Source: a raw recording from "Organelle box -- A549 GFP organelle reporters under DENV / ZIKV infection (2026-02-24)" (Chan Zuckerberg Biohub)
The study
Live A549 human lung adenocarcinoma cells, each well carrying one GFP-tagged organelle marker, were imaged every 6 h on a spinning-disk confocal in two uninfected wells, a Dengue-virus well and a Zika-virus well.

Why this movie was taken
It is one of many fields in a systematic collection pairing organelle reporters with label-free images under infection; it was not chosen for what it shows. This field is from the Zika virus well, D1. Left: GFP-tagged MAP4, a marker for microtubules, as the archive's maximum projection, which may not span the cells' whole depth (gamma 0.7, fixed contrast; the brightest parts can saturate). Right: label-free phase of the same field, one plane. Scale 0.352 µm per pixel. There are only four frames, at 0, 6, 12 and 18 h after the first; filming began a few hours after virus was added, and the dose is not given. No channel reports which cells are infected. Cells can move, divide or detach unseen between frames. Bleaching, drift and focus were not corrected. Fields of one well may overlap and are not independent replicates.

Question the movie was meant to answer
Do the microtubule marker and the cells' appearance in phase change over 18 h in a Zika-virus-exposed well, and if so, how?

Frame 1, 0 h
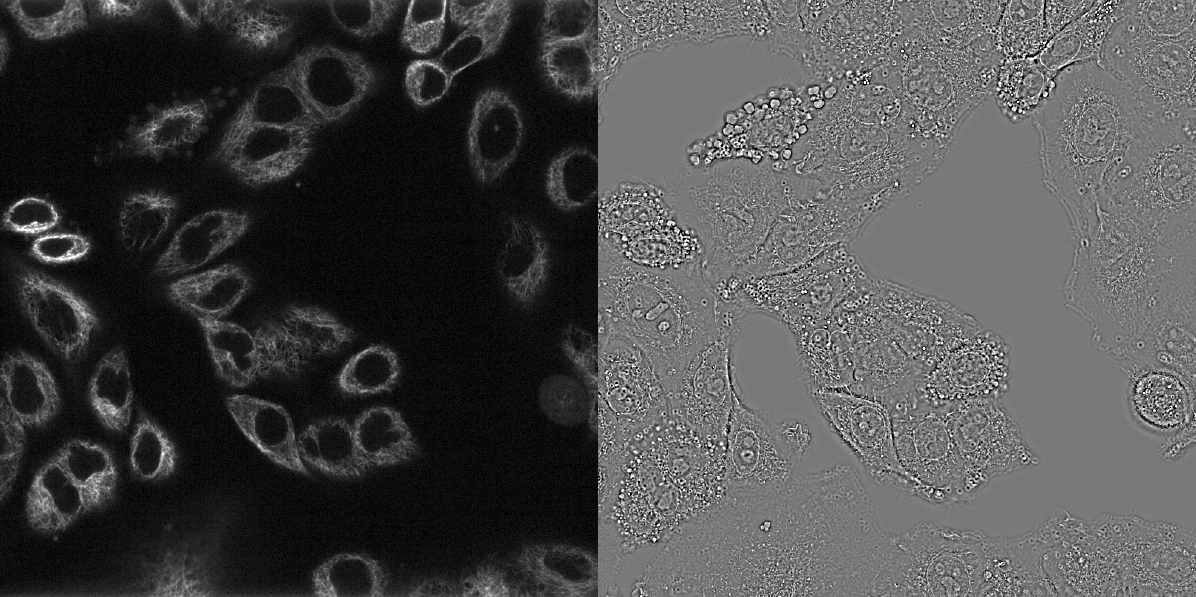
A549 cells are epithelial, and here they grow as spread islands with bare substrate between them, about a quarter of the field. Microtubules give each cell its transport tracks, position the nucleus and organelles, and build the spindle at division. MAP4 binds along the microtubule lattice and stabilises it, so the GFP-tagged protein reports polymer together with the MAP4 bound to it. Zika virus replicates on ER membranes, and in other work, including on A549 cells, its replication vesicles gather at one side of the nucleus and microtubules condense into a cage around both [PMC13288479]. The experiment asks whether the network and cell form change over the next 18 h.

Most cells now hold an intact interphase network, with fine filaments densest around a MAP4-free nucleus and thinning outward. A few have indented or paired nuclei with dense microtubules packed in the notch or between them. That would fit early viral remodelling, but A549 cells in the uninfected wells look alike, and nothing here identifies infected cells.

Some cells already look stressed: one is fringed with blebs yet keeps filaments, and a compact, granular pair at the left edge has bright, ring-like MAP4, probably from crowding of the network as the cells contract. One rounded cell near the right edge, still held by retraction fibres, has dim MAP4 with only a faint central focus. It is probably in mitosis with its spindle mostly outside the imaged depth.

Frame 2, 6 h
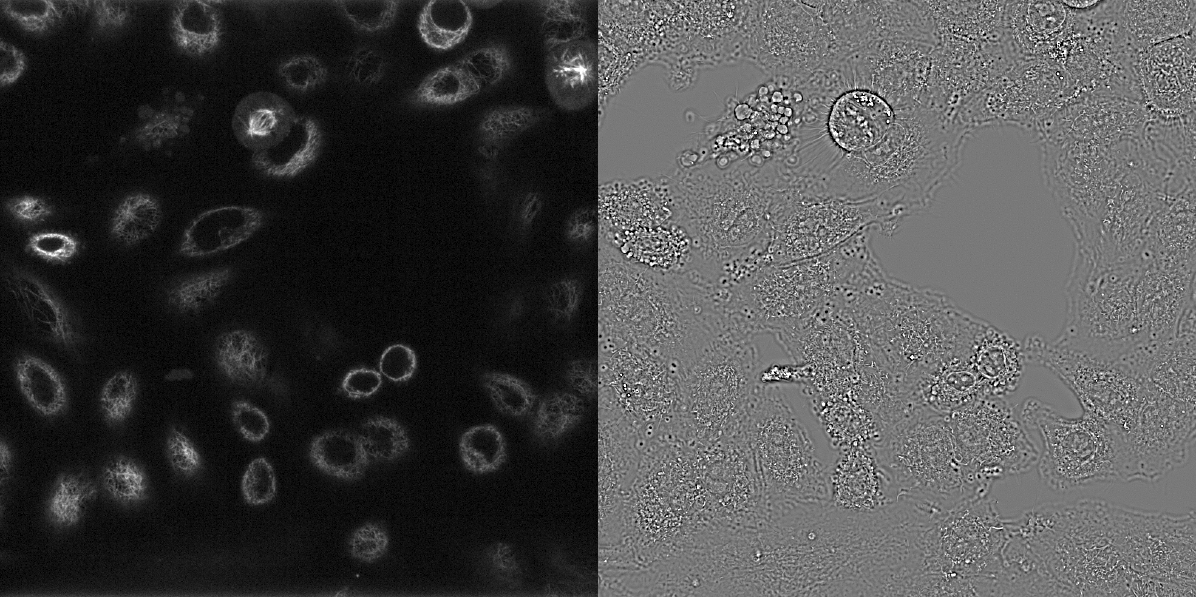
The population is still cycling and spreading, with no shared collapse of the microtubule network. Two rounded cells, one beside the blebbing cell and one at the upper right edge, have replaced their interphase arrays with bright spindles; the first is still tethered by retraction fibres. Elsewhere, two close pairs of small, compact cells stand where single cells were, probably daughters. Cells have also spread into the bare substrate, halving it to about 12% of the field.

The blebbing cell still carries large blebs, but its MAP4 has dimmed by about half and its nuclear ring has given way to a faint central mesh. That could mean it is losing polymer on the way to apoptosis, or only that its network now lies mostly outside the imaged depth; the surviving texture means death cannot be assumed. The earlier dim rounded cell is gone and spread cells occupy the area, so it probably divided, though it may have detached.

Many other cells also show a mesh instead of a nuclear ring and look dimmer, and cell edges in phase have defocus fringes, so a different depth is probably imaged and this is not evidence of microtubule loss. For the same reason, the lower-left cell with two nuclei, now seen as two small meshes, may simply be sectioned above or below both nuclei, so this does not show whether it has divided.

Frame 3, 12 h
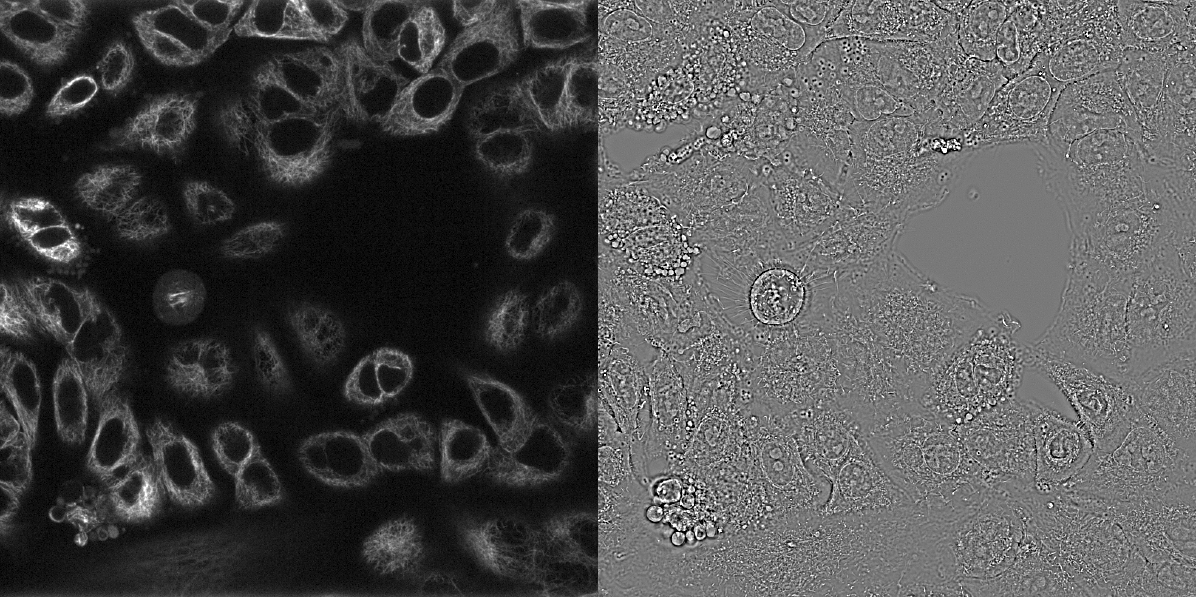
Microtubule arrays remain intact in most cells 12 h in, and the population is still dividing. Filaments again surround the nuclei and extend outward in many cells, supporting the view that the 6 h dimming was mostly imaging depth. The blebbing cell makes the same point: a cell in its place, still bearing blebs, holds a full filament network around its nucleus, so it had probably not died. One newly rounded cell in the left centre holds a short spindle of bright bundles within diffuse MAP4. In other cells, mitotic phosphorylation loosens MAP4 from microtubules, which could explain that soluble pool. The earlier spindles are gone; paired nuclei near the first site may belong to its daughters. Neighbouring cells have also spread, almost closing the upper-left gap and narrowing the central one, so only about 6% of the field stays bare. Two compact, blebbing cells with ring-like MAP4 now lie along that upper-left gap.

Death remains scattered: at lower left, a cell has broken into blebs around a bright MAP4 remnant, resembling apoptosis, in which microtubules can reassemble into a network late on [PMC5713361]. The stressed left-edge pair now looks like one bright, blebbing array with two nucleus-sized voids. The compact pair in the lower centre has similarly merged in outline, so my reading of them as separate daughters is less secure: tight apposition, overlap, failed cytokinesis or fusion could explain it. None of this is a specific sign of Zika.

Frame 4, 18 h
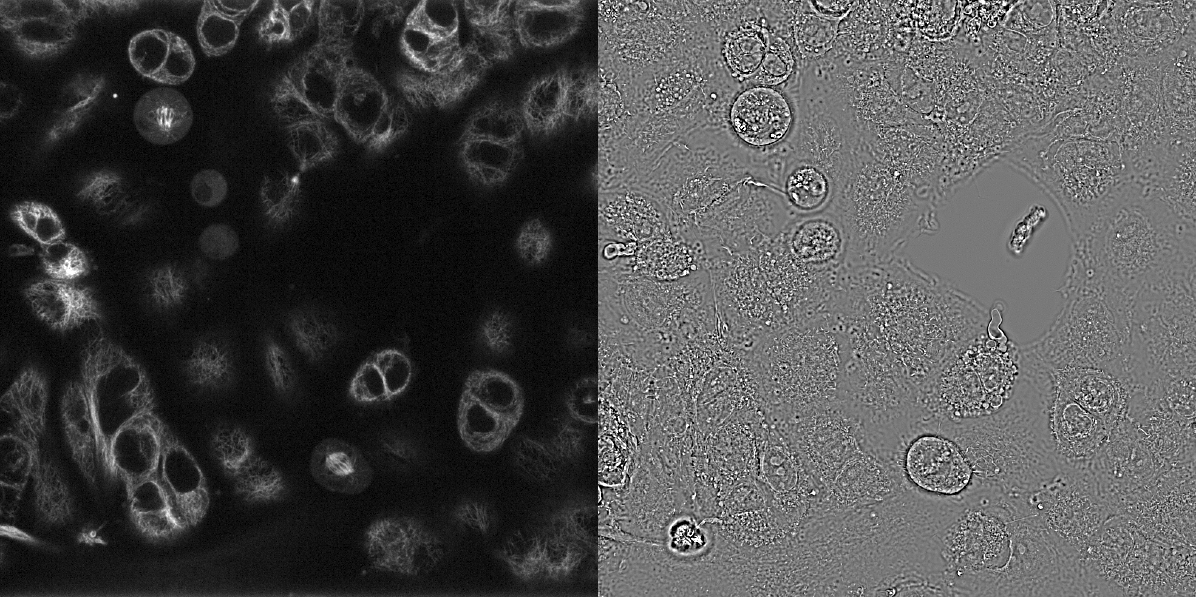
The population is still dividing at 18 h, with no shared microtubule collapse. Two rounded cells, at upper left and lower centre, carry bright spindles within diffuse MAP4, and spreading neighbours have closed the upper-left gap. The upper-left spindle stands where the blebbing cell was, but whether that cell rounded up or moved away cannot be told. The 12 h spindle is gone. Two smaller round cells 24 to 40 µm from its site, about 13 µm across against about 19 µm for that mitotic cell, have even, diffuse MAP4 without filaments, and one encloses a round MAP4-poor body. They are more likely cells detaching or dying than daughters, which in other fields rebuild filaments while still round.

The fragmented cell at lower left has shrunk to a dense body with a scrap of MAP4, consistent with late apoptosis. The stressed left-edge cells keep bright filaments, show fewer blebs, and are again two touching arrays, so blebbing has not led to visible death and their merged look at 12 h was probably close contact rather than fusion.

Near the lower left, thick microtubule bundles flank a large, notched, nucleus-sized void among tightly packed cells. Viral remodelling could do this: in infected A549 cells, cages are common by 24 h after infection [PMC13288479]. Crowding could too, and uninfected wells also hold notched nuclei and thick bundles. The lower-centre pair still shares one outline, making brief overlap less likely. Dimmer meshes elsewhere again probably reflect imaging depth. Without an infection marker, none of this can be assigned to Zika.

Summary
A549 cells keep a microtubule array around the nucleus for transport and organelle positioning, and rebuild it as a spindle to divide. GFP-MAP4 reports polymer together with the MAP4 bound to it. At 0 h most cells held dense perinuclear filaments, and most arrays still visible at 18 h kept an interphase form. Cells continued to enter mitosis: a dim, rounded, probably mitotic cell stood at 0 h, two spindles at 6 h, one at 12 h and two at 18 h, while the earlier ones had gone. Spreading cells cut the bare substrate from about 23% of the field to 12, 6 and 4%, closing the upper-left gap by 18 h. Clear death was rare: one cell at lower left was fragmented at 12 h and had shrunk to a dense body by 18 h, resembling apoptosis. A blebbing cell whose MAP4 dimmed at 6 h appeared to have a full network again at 12 h, and a stressed left-edge pair stayed blebbed and bright without visibly dying. By 18 h a few crowded cells had thick bundles beside notched nuclei, and several outlines enclosed two nuclei.

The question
Partly. Individual cells changed, but the field shows no shared microtubule collapse, no general rounding and no widespread death over 18 h. All four frames support this, although the meshes at 6 and 18 h probably reflect imaging depth, so brightness cannot be compared reliably. The clearest changes are division (6, 12 and 18 h), one apoptosis-like death (12 to 18 h) and gap closure. Three uninfected fields from two wells look much alike: they also fill their gaps, form spindles and hold paired or notched nuclei, thick bundles and blebbed cells, and one contains a fragmenting cell. Bundles around a notched nucleus at 18 h could fit the viral cage described in Zika-infected A549 cells [PMC13288479], but indented nuclei existed at 0 h and occur without virus. Nothing here is distinctive of Zika. That does not rule out an effect, because infected cells are unmarked, the dose is unknown and only a few fields were compared.

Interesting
1. Paired nuclei within one MAP4 outline. The lower-centre pair looked like two cells at 6 h but shared an outline at 12 and 18 h; at 18 h similar pairs lie to its right and at upper left. Tight apposition of neighbours, failed cytokinesis or fusion could explain this; similar pairs are common in uninfected wells, and the left-edge pair merged in outline at 12 h but was separate at 18 h, which favours apposition. Confidence is moderate that the outlines are shared, low on cause. Test with membrane and DNA labels, imaging every few minutes, and matched uninfected wells.

2. Blebbing without death. The left-edge pair kept bright filaments for 18 h, and a blebbed cell in the other blebbing cell's place had a full network at 12 h despite a dim mesh at 6 h. Retained microtubules may mark sublethal stress. Confidence is moderate for persistence and for that cell's identity, low for mechanism. Test with z-stacks, caspase and membrane-integrity reporters, plus viral antigen staining.

3. Two small round cells with diffuse MAP4 at 18 h, near the vanished 12 h spindle. Their small size, lack of filaments and, in one, a MAP4-poor round body favour detaching or dying cells over mitotic cells or daughters. Confidence is low. Test with frequent z-stacks, a DNA label and a caspase reporter.

